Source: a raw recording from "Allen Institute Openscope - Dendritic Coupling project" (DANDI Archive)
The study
Awake head-fixed mice, free to run on a wheel, watch a screen while a dual-beam two-photon mesoscope records two depths of a visual cortical area at once. Mice are habituated to Gabor sequences and natural movies, whose patterns are violated in later sessions. The collection was made to ask whether coupling between apical dendrites and somata depends on how well visual input matches predictions.

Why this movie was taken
It is one excerpt of many, not chosen for what it shows, with natural movies in their habitual forward direction. Male mouse 644972 (Rbp4-Cre;Camk2a-tTA;Ai93, 154 days), lateromedial visual area. GCaMP6f in layer 5 pyramidal neurons brightens when calcium rises. Left: nominal depth 31 µm, aimed at apical dendrites; right: 324 µm, aimed at cell bodies. A bright cell can ghost at the same spot in the other panel. Clip 0 to 50.11 s, 160 frames, each averaging 3 raw frames (9.5 Hz); motion-corrected and denoised by the authors; fixed contrast set separately per panel, gamma 0.7; scale not recorded. Movies: 'flower' 0.8-9.8 s, 'worms' 10.8-19.8, 'flower' 20.8-29.8, 'Touch of Evil' 30.8-39.8 and 40.8-49.8, with 1 s blanks between. Mean running speed 0 cm/s throughout.

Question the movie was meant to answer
How does calcium activity in each plane behave during familiar movies and blanks, and is it related between planes?

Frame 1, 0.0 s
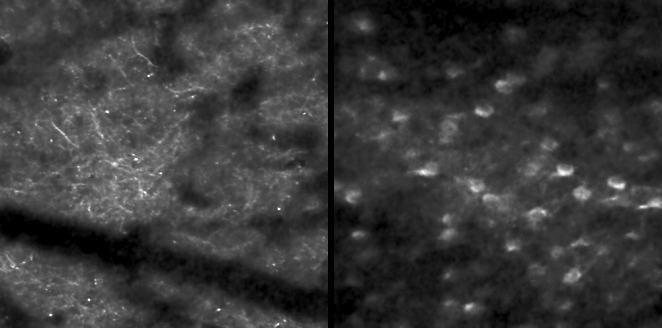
These are layer 5 pyramidal neurons of a higher visual area, sampled at two ends of the cell. At the deeper plane, somata appear as rings or crescents around darker centres, as expected when GCaMP6f fills cytoplasm but stays out of the nucleus. Near the pia, the label forms a fine mesh of thin processes and bright puncta, probably tuft branches with spines or varicosities. The broad unlabelled band crossing it is most likely a surface vessel, which excludes labelled neurites and shades tissue below.

From other work, perisomatic and basal dendrites collect much of the feedforward drive, while tufts in layer 1 receive long-range feedback. Back-propagating spikes and dendritic calcium spikes can link the two compartments, yet tuft branches can also be active locally. The experiment asks how tightly they are coupled when input is predictable; here the movies are familiar and the mouse is stationary.

The first movie starts at 0.8 s, so this is the preceding blank. A few somata and short dendritic segments outshine their neighbours, but one frame cannot separate raised calcium from strong indicator expression or better focus. It serves as a reference, and no branch can yet be assigned to a particular soma.

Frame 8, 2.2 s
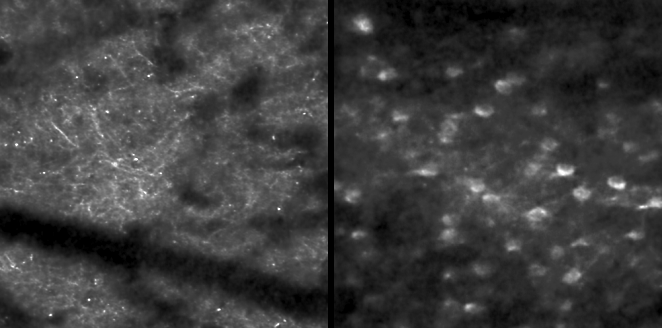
A long, beaded process near the pia switches on about a second after the flower movie begins. Some ten puncta, spaced along one thin arc across nearly half the field, light from 1.6 s, peak around 1.9 s and are fading at most sites by 2.2 s. Even spacing along so long and thin a path suggests boutons of a single axon, perhaps a collateral of a labelled layer 5 cell here or in another area, more than spines on one dendrite. One presentation cannot separate visual drive from spontaneous activity.

Layer 5 somata respond sparsely: a few gain calcium, a few lose it, and most hold steady. One soma near the edge of the deeper field brightens from about 1.9 s, alongside the beaded process, though it also flickered during the blank. A faint soma below the central cluster emerges from about 1.6 s and keeps strengthening, probably reflecting new spiking. The elongated soma beside that cluster fades, as expected when GCaMP6f signal decays after earlier firing.

A thin superficial dendritic segment bright at the start of the blank has dimmed, so part of its initial brightness was calcium. Nothing yet ties the puncta to a soma.

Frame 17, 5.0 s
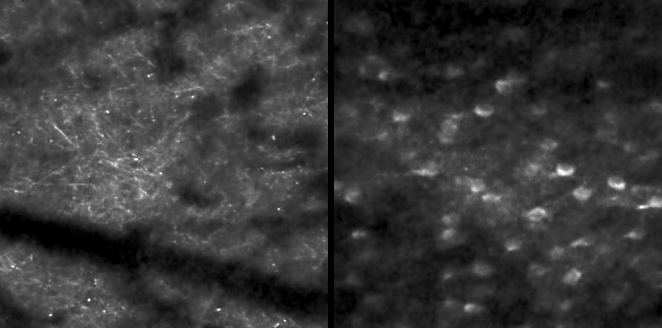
Layer 5 somata are firing in brief, staggered episodes during the flower movie rather than as a synchronised population. The strongest is a soma in the right-central group, which starts to climb by 2.5 s, saturates at 2.8 s and is back near its starting level by 3.8 s, fitting a short spike burst. The soma near the field's edge loses most of its signal by 3.2 s and has sunk almost into the background by 4.1 s, while a neighbour below it peaks at 2.5 s. A large lower soma rises more gradually to about 3.5 s and fades more slowly, and a soma near the side margin is bright at 2.5-2.8 s and again at 4.4 s, suggesting two bursts. GCaMP6f decay spreads the apparent duration of each. Many other somata barely change.

Near the pia, the beaded process has faded and a few other puncta flare around 2.8-3.2 s, close in time to the somatic peaks but not traced to them. A long, thin process becomes clearer from about 4.1 s and persists at 5.0 s. Its extent along one line suggests calcium entry throughout a neurite, perhaps a tuft branch or an axon. Its delay after the main somatic peaks says nothing firm about coupling without traced connections.

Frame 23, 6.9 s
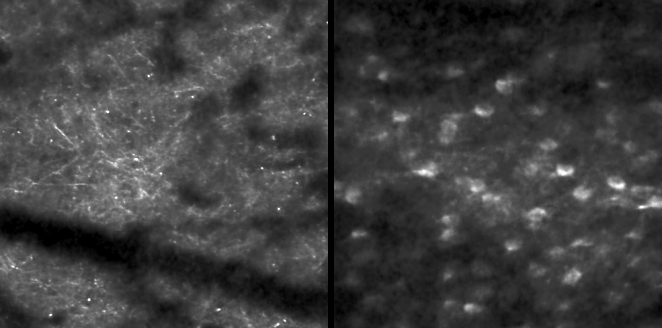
Layer 5 activity stays sparse and staggered midway through the flower movie, with no population-wide rise in calcium. An elongated soma left of the central cluster, relatively dim through 6.0 s, brightens over the last few frames and is clearest at 6.9 s, probably after new spiking. A soma in the lower part of the field and a smaller one near the side edge lose signal, consistent with calcium clearance and GCaMP6f decay. Most of the brightest somata hold nearly constant, so their brightness alone is poor evidence of current firing; strong expression or sustained activity could explain it.

Near the pia, a short row of puncta flares around 6.0-6.3 s and has largely faded by 6.9 s, while an oblique thin neurite becomes clearer from about 5.7 s. The shared timing within the row could reflect calcium entering one dendrite's spines or one axon's boutons. The row peaks before the elongated soma, but nothing shows they belong to the same cell.

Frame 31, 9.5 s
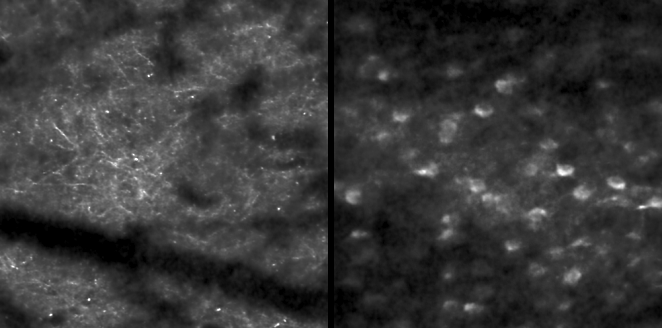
Calcium surges near the pia just ahead of a somatic peak, the clearest paired event so far. A straight neurite strengthens by 7.2 s and flares at 7.6 s, as do branching processes beside a dark, probably vascular, gap; all have largely collapsed by 8.2 s. The elongated soma left of the central cluster, raised since 6.9 s, climbs again to its peak at 7.9 s and is clearly weaker by 8.5 s, consistent with a short burst of spikes. In other layer 5 neurons calcium rises and decays faster in dendrites than in the soma (PMC6974354), so this lead of one 0.3 s frame does not show that the tuft fired first.

The straight neurite runs almost directly above the elongated soma, so it could be its tuft. A ghost is unlikely, because the neurite is much longer than the soma and fades while the soma is at its brightest. The branching processes lie over a third of a field away and may belong to another cell. Back-propagating spikes or a dendritic calcium spike could link soma and neurite, but so could shared input, and one coincidence cannot decide. Later, the soma at the side edge peaks at 8.5 s and has lost about half that rise by 9.5 s without an obvious new tuft flare, so somatic activity is not always matched in the sampled superficial branches.

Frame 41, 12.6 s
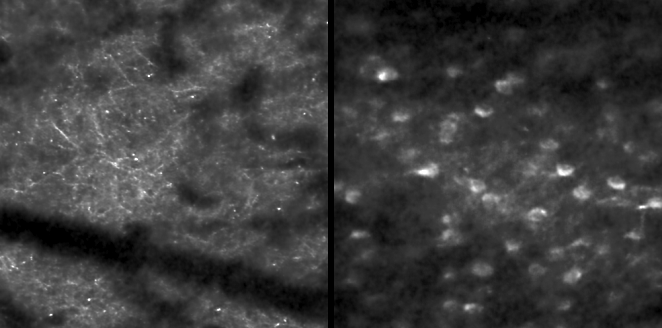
Layer 5 somata show no common response to the change of scene, but the beaded process near the pia does follow it. Its row of puncta, lit about a second after the first movie began, lights again from 11.3 s and peaks at 11.7 s, roughly 0.9 s into 'worms'. The return of the same beads at a similar delay after a different movie suggests an axon driven by movie onset, though two presentations cannot exclude chance. Most somata keep their brightness through the blank (9.8-10.8 s) and the start of 'worms', so much of their signal is baseline expression or sustained activity.

Individual cells become active slightly later. A soma among the sparse cells at the upper margin stays dim through 12.0 s, then jumps by 12.6 s, probably from a spike burst. The elongated soma brightens gradually from 11.7 s to 12.6 s, along with the tapering process at its end, suggesting calcium entry into a proximal dendrite as well. A dim lower soma becomes distinct too. A later feature of the movie or spontaneous firing could drive them.

The straight neurite that flared with the elongated soma at 7.6 s stays at its resting level, and no tuft branch surges. The active cells' tufts may lie outside this plane, or their spikes may not have raised calcium detectably in the sampled branches.

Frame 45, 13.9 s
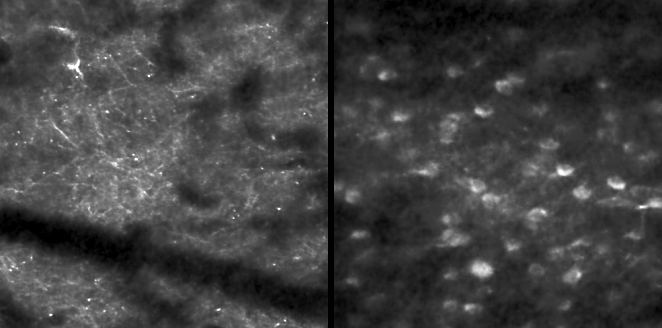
Calcium surges through one branched superficial neurite, the most abrupt tuft event so far. At 13.6 s it is barely visible; by 13.9 s its branch point, short arms and a curved stretch beyond are bright, while the surrounding mesh stays unchanged. The thick, forked shape suggests an apical tuft dendrite more than an axon. Calcium rising in several connected segments within about 0.3 s probably reflects a dendritic calcium spike or a back-propagating burst.

At the deeper plane, a large lower soma brightens slightly by 13.2 s, then rises most steeply over the same final step. A soma above it and its adjoining process also strengthen. These cells could share input with the tuft, or one could own it, but neither matches the flare's position or shape, so ghosting is unlikely and the connection is untested.

Meanwhile, the upper-margin and elongated somata decline by 13.9 s, as expected when calcium clears after the firing inferred at 12.6 s.

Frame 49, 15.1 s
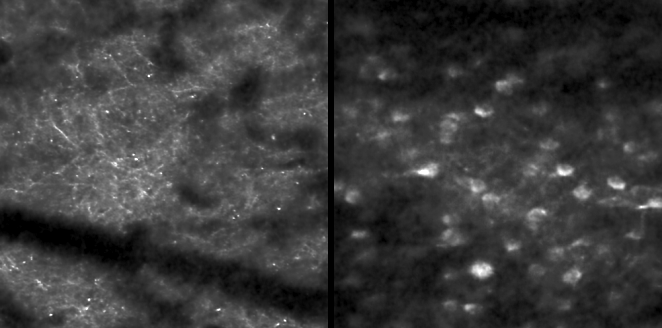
The elongated soma left of the central cluster fires its strongest burst so far: calcium jumps by 14.2 s, peaks at 14.5 s and falls by 15.1 s, still above its starting level. Its tapering process brightens too, consistent with spikes opening calcium channels in the proximal dendrite.

Near the pia, a second set of thick, separate neurite segments flares beyond the large vessel. They rise at 14.2 s, mostly peak at 14.5 s and are dim again soon after 15.1 s, matching the elongated soma frame for frame. They could be parts of its tuft, but they lie over a third of a field from it, so input shared with another cell is as likely. A small soma at the side edge also peaks at 14.5 s.

The branched tuft neurite stays bright through 14.5 s, dims sharply by 14.8 s and is nearly back in the mesh by 15.1 s. Its rise preceded the elongated soma's by roughly one 0.3 s frame, far longer than spikes take to travel between tuft and soma, so this burst did not trigger it. The large lower soma that rose with it remains bright, while the soma above and its process fade. The straight neurite that flared at 7.6 s shows no flare during this stronger somatic burst, which weakens the case for that coupling.

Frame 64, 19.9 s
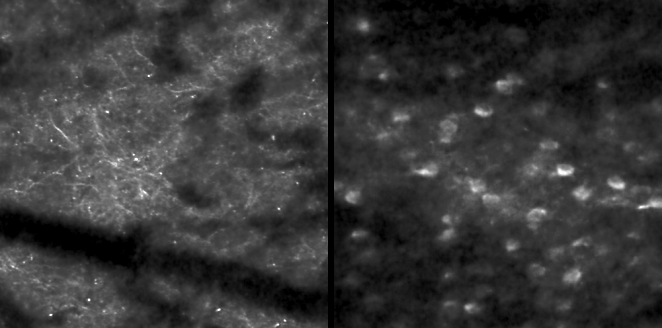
The large lower soma probably keeps firing well after the tuft flare that rose alongside it, then stops. It is still bright at 15.8 s, although the tuft branch had nearly returned to baseline by 15.1 s, then drops sharply by 16.7 s and is lost by 18.0 s. Its resting signal is therefore low, and the plateau probably needed repeated spiking, since GCaMP6f would otherwise decay sooner. If it owns that branch, its later spikes did not keep calcium high there.

Other cells act on their own schedules. A small cell body or process above the ring-shaped somata flares at 15.8-16.1 s and is down by 16.7 s. The side-edge soma climbs from about 17 s to a peak at 19.2 s, and the elongated soma recovers until then before fading. The soma near the field's edge that fired at 2.2 s jumps after 18.9 s and peaks at 19.5 s. It is already falling as the movie ends at 19.8 s, so this is not an offset response.

Near the pia, the row of puncta by the side margin that flared at 6.0 s lights again at 16.1-16.4 s, when no movie starts, then fades over about a second. Its members again rise together, as expected for boutons of one axon or spines of one dendrite. Its source soma is not identified.

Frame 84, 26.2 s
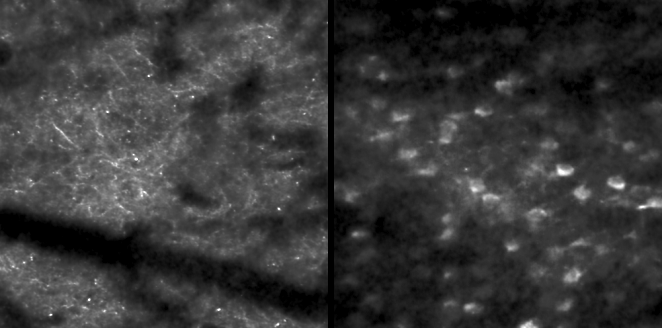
The beaded process near the pia fires after a third movie onset, while layer 5 somata keep separate schedules as 'flower' repeats. The same row of puncta rises from 21.4 s and peaks at 21.7-22.1 s, about 1-1.3 s after onset at 20.8 s, much as it did in the first showing. The soma near the field's edge fires in the same window, bright at 21.7-22.1 s and almost gone by 24.0 s, also repeating its timing from the first showing. It stayed dark when 'worms' lit the puncta and fired at 19.5 s without them, so the two are probably separate cells.

A cell beside the ring-shaped soma, or the lower part of that pair, rises at 24.9 s, peaks at 25.2 s and is mostly down by 25.8 s while its neighbours hold steady, probably after a brief spike burst. A short superficial neurite near the side margin flares at 24.9 s and is almost gone by 25.5 s. Their onsets match, but more than half a field separates them, favouring shared drive or chance over one cell. A soma at the lower margin appears only at 26.2 s.

Slower changes are harder to read: the elongated and side-edge somata fade, while a soma next to the elongated one gradually emerges.

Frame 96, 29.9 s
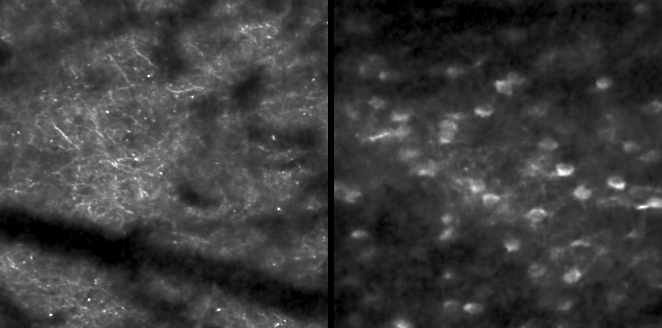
Layer 5 neurons end the repeated flower movie with brief, separate bursts at the deeper plane. A thin, tapering process at the left, well apart from the elongated soma followed earlier, stays dim through 28.7 s, blazes along its length at 29.3 s and has partly faded by 29.9 s. This suggests calcium entry along one dendrite, probably driven by spikes in a soma outside the plane, then clearance. The elongated cell itself stays flat. It burst about 7.1 s into the first flower showing but does not do so at the matching time here, so that firing did not simply follow the scene.

A second lower-margin soma flares in the same frames as the process, peaking at 29.3 s, while the one noted at 26.2 s is gone by 27.4 s. The process and this soma lie over half a field apart, so shared drive or chance is likelier than one cell. An upper soma brightens at 29.9 s, too soon after offset at 29.8 s to be a likely response to it.

Near the pia, a short wavy neurite strengthens gradually from about 28 s and persists, before the deep bursts. No superficial branch flares abruptly at 29.3 s, so these bursts lack an evident partner in the sampled tufts.

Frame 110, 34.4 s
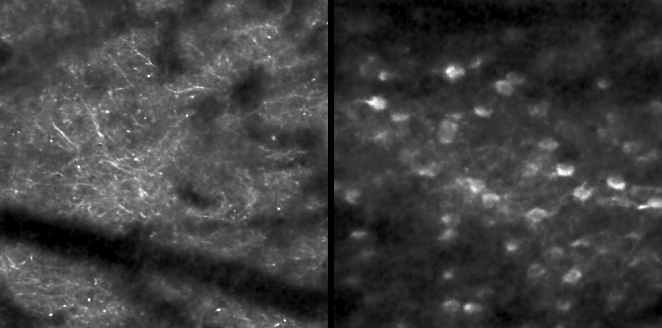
Layer 5 neurons fire one after another early in 'Touch of Evil', which began at 30.8 s. A soma at the left of the deeper field, a dim outline through 31.5 s, brightens slightly by 32.1 s, reaches a high plateau by 32.8 s along with its tapering process, stays high at 33.7 s and is declining by 34.4 s. The fast rise and slower fall fit a spike burst that spreads calcium into a proximal dendrite. A soma near the side margin then flares at 33.4 s and is back near rest by 34.0 s, and another soma above the left one jumps between 33.7 and 34.0 s and is still bright at 34.4 s. Staggered by half a second or more, they share no common onset.

The upper soma lit around the blank fades by 31.5 s, and the lower-margin soma dims more slowly, as calcium clears.

Near the pia, the beaded process that followed earlier onsets lights only faintly at 31.8-32.5 s. An oblique neurite by the upper margin peaks at 32.5 s, and a short neurite at the far upper margin rises at 32.8 s, peaks at 33.1 s and is mostly gone by 33.7 s. The latter overlaps the left cell's burst but lies almost a field's width away; since tufts usually spread roughly above their soma, shared drive or chance is likelier than one cell.

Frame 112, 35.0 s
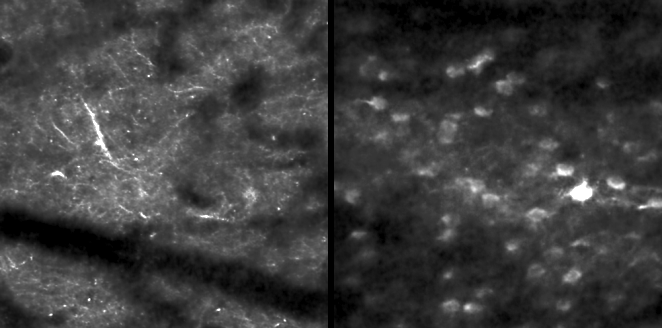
Calcium surges in both compartments within the same frame, the strongest paired event so far. A soma in the right-central group, still a ring around its nucleus at 34.4 s, saturates by 34.7 s and stays so at 35.0 s, with short processes standing out around it. This suggests a strong spike burst; the saturated display hides the dark nucleus and any later rise.

Near the pia, a long, thick neurite, a short curved one and segments nearer the large vessel also flare by 34.7 s and mostly persist. Coordinated entry into separate segments fits dendritic calcium spikes or back-propagating bursts. They could belong to one tuft, perhaps this soma's, though the long neurite lies about half a field away; input shared across cells is also possible. A hazy patch directly above the soma is probably its ghost, but the other segments lie elsewhere.

Separately, the two left somata fade as calcium clears, while a process beside the upper one steadily brightens, so the surge is not population-wide.

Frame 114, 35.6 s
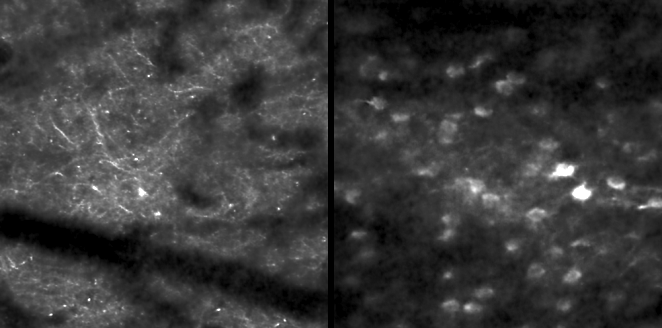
A second layer 5 neuron now joins the first, while the tuft branches that flared with the first lose calcium. The soma just above and beside the saturated one is still a crescent around its nucleus at 35.3 s, then fills in and saturates by 35.6 s with a short process at its base, as expected from a strong spike burst. Its lag of nearly a second argues against a single synchronous volley, though shared, prolonged drive remains possible.

Near the pia, the long neurite and the curved one fade sharply by 35.3 s and further by 35.6 s. The first soma stays saturated, but its surrounding processes and the suspected ghost above it weaken, so its calcium is probably falling too, unseen behind the clipped display.

A compact superficial spot and smaller ones nearby light up in the same frame as the second soma. They may be dendrites crossing the plane; no equally bright soma sits at that position, so a ghost is unlikely, but the match in timing does not show that they belong to this cell. The process near the upper somata also dims.

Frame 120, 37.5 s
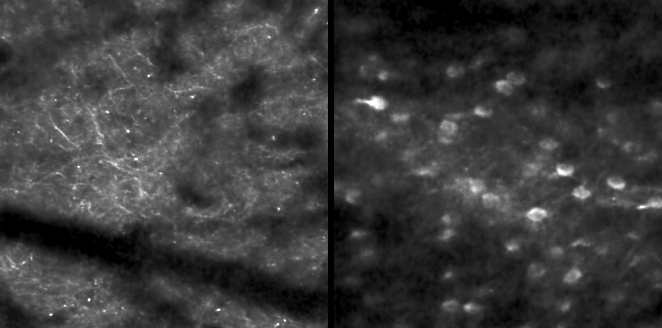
Calcium now clears from the two paired layer 5 somata while other neurons take over firing. Both stay saturated through 35.9 s, then shrink back to a ring and a crescent around the nucleus between 36.2 and 36.9 s, as expected if spiking has stopped and GCaMP6f is decaying. The compact superficial spot that lit with the second soma is almost gone by 36.2 s, again faster than the soma.

A small soma at the upper left flares at 36.6 s and has fallen by 37.2 s, probably a brief burst. The left soma with the tapering process then rises slightly and saturates at 37.5 s, process included, in the same frame as another central soma brightens.

Near the pia, a short neurite at the far upper margin lights from 37.2 s. It is probably the one that flared with this left cell at 32.8 s, so chance becomes less likely, although the distance still favours shared drive over one cell.

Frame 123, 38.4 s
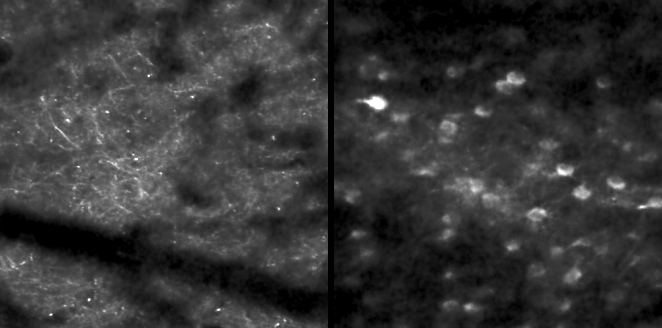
Calcium rises briefly in both compartments again. The upper member of the touching pair in the upper central part of the deeper field climbs at 37.8 s, saturates at 38.1 s and falls back by 38.4 s, fitting a short spike burst, while its partner only fades. Near the pia, three separate segments above the left soma follow the same course, rising at 37.8 s, peaking at 38.1 s and largely fading by 38.4 s.

That timing favours the upper central soma, but position favours the left soma, which stays saturated throughout, probably after further spiking. The segments could be its tuft, with dendritic calcium entering later than the somatic rise and clearing faster. One segment lies almost directly over the left soma, but it fades while that soma stays saturated, so it is unlikely to be its ghost; the others do not match an active soma. Shared drive remains possible too, since a right-central soma also bursts, peaking at 37.8 s and down by 38.4 s.

The left cell's tapering process dims and the far-margin neurite largely fades while its soma stays filled, so calcium again outlasts in the soma.

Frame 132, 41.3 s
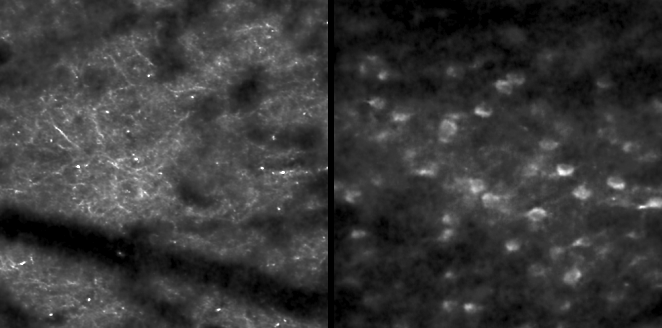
Firing winds down in the deeper plane as 'Touch of Evil' ends at 39.8 s. A ring-shaped soma in the right-central group saturates by 39.1 s, is already falling at 39.4 s and is a ring again by 39.7 s, fitting a short spike burst. The left soma stays saturated through 39.4 s, then shrinks to a dim outline by 41.0 s, its process fading with it. It starts to decline before the movie ends, so calcium clearance after firing stops explains this better than a response to the offset. Most other somata hold steady through the blank and 0.5 s into the repeat, with no shared onset response.

Near the pia, a small patch brightens at 39.1 s, away from the ring-shaped soma's position and therefore unlikely to be its ghost. A row of puncta near the side margin is faint at 40.3 s, before the repeat begins at 40.8 s, and strong by 41.0 s. It could be one axon's boutons or one dendrite's spines. No soma brightens with it, so its source may be local dendritic or axonal activity, or cells outside the plane.

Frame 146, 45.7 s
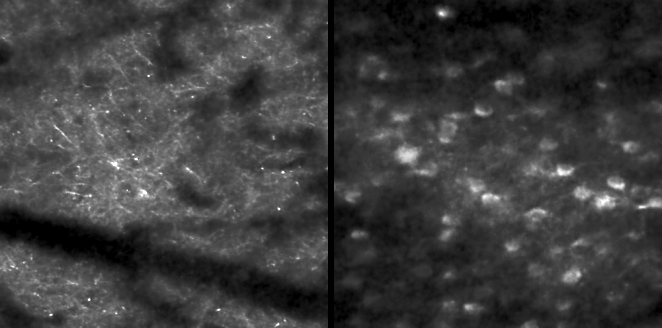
Layer 5 firing resumes as separate bursts during the repeated 'Touch of Evil', after another response of the beaded process near the pia. Its puncta light from 41.9 s and peak at 42.2 s, about 1.4 s after onset at 40.8 s, more clearly than in the first showing.

An upper soma and its process, barely visible at 41.9 s, flare by 42.9 s and have mostly faded by 43.5 s, as expected from a short spike burst. A short superficial neurite follows the same course, peaking at 42.9 s, and lies only about a tenth of a field away, so it could be a branch of this cell's tuft. An upper-margin soma and a left soma brighten by 45.1 s and strengthen by 45.7 s, when a previously dim right-central cell peaks.

Near the pia, the side-margin puncta fade by 42.9 s. A compact spot flares alone at 44.4 s, then several short neurite segments rise at 45.4 s and peak at 45.7 s. That course matches the right-central cell rather than the left one, which began earlier; they do not sit over either, so ghosting is unlikely and ownership is open.

The ring and crescent cells that saturated about 4-5 s into the first showing stay near rest through the matching period, so their surge was not repeated even with familiar content.

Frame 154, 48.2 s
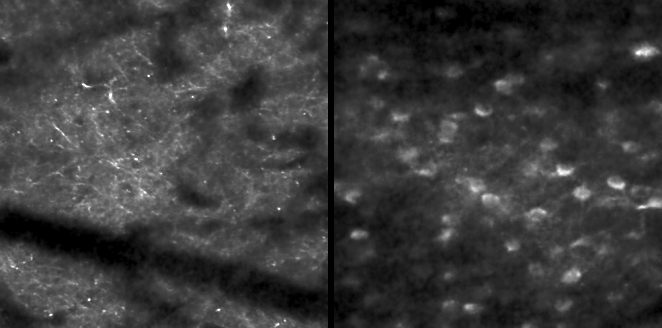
Layer 5 activity passes from cell to cell, accompanied by two strong tuft events. The left soma saturates at 46.0 s and declines from 46.6 s as calcium clears, while the segments that lit at 45.7 s are already dim at 46.0 s.

In the first tuft event, several thick neurite segments beyond the large vessel flare at 46.0 s, peak at 46.3 s and are mostly gone by 47.0 s. A lower-margin soma follows the same course, and one segment passes almost above it, so it may own that branch; other segments lie more than a third of a field away. A large lower soma and the lower member of a touching pair peak slightly later, at 46.6 s. A short neurite near the side margin follows at 47.0 s, close to where one flared when this same pair member fired near 25 s, which hints at shared drive across over half a field.

In the second, calcium rises abruptly between 47.3 and 47.9 s in a branched superficial neurite and in separate segments at the upper margin, both dimmer by 48.2 s. Both events suggest dendritic calcium spikes or back-propagating bursts. A soma in the far upper corner brightens sharply at 47.9 s and stays up. It matches neither flare's position, making a ghost unlikely; the branched neurite lies over half a field away, favouring shared drive or chance over one cell.

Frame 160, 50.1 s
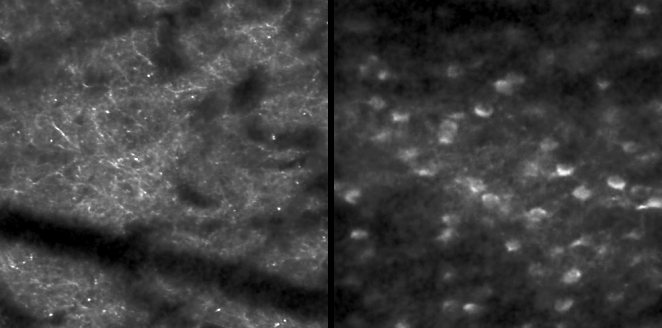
Calcium clears after the paired event, faster in the tuft than in the soma. The branched superficial neurite and upper-margin segments have almost sunk into the mesh by 48.5 s, while the far-corner soma fades more gradually and is faint by 49.2 s. That order is expected if thin dendrites clear calcium quickly, so it does not show that they belong to this cell.

A lower-margin soma then flares at 49.5 s, before the movie ends at 49.8 s, and has mostly faded by 50.1 s, without an obvious superficial partner beyond one small spot well away from it. The lower member of the touching pair brightens modestly. A soma at the upper margin emerges by 50.1 s, too soon after offset to attribute to the blank.

Across this clip, bursts are sparse and staggered, with no population-wide response to familiar movies or blanks. The exception is the beaded process near the pia, which lit about a second after each of the five movie onsets, once only faintly. Some somatic and tuft events coincide, but others lack partners; untraced branches and single trials leave true coupling unresolved.

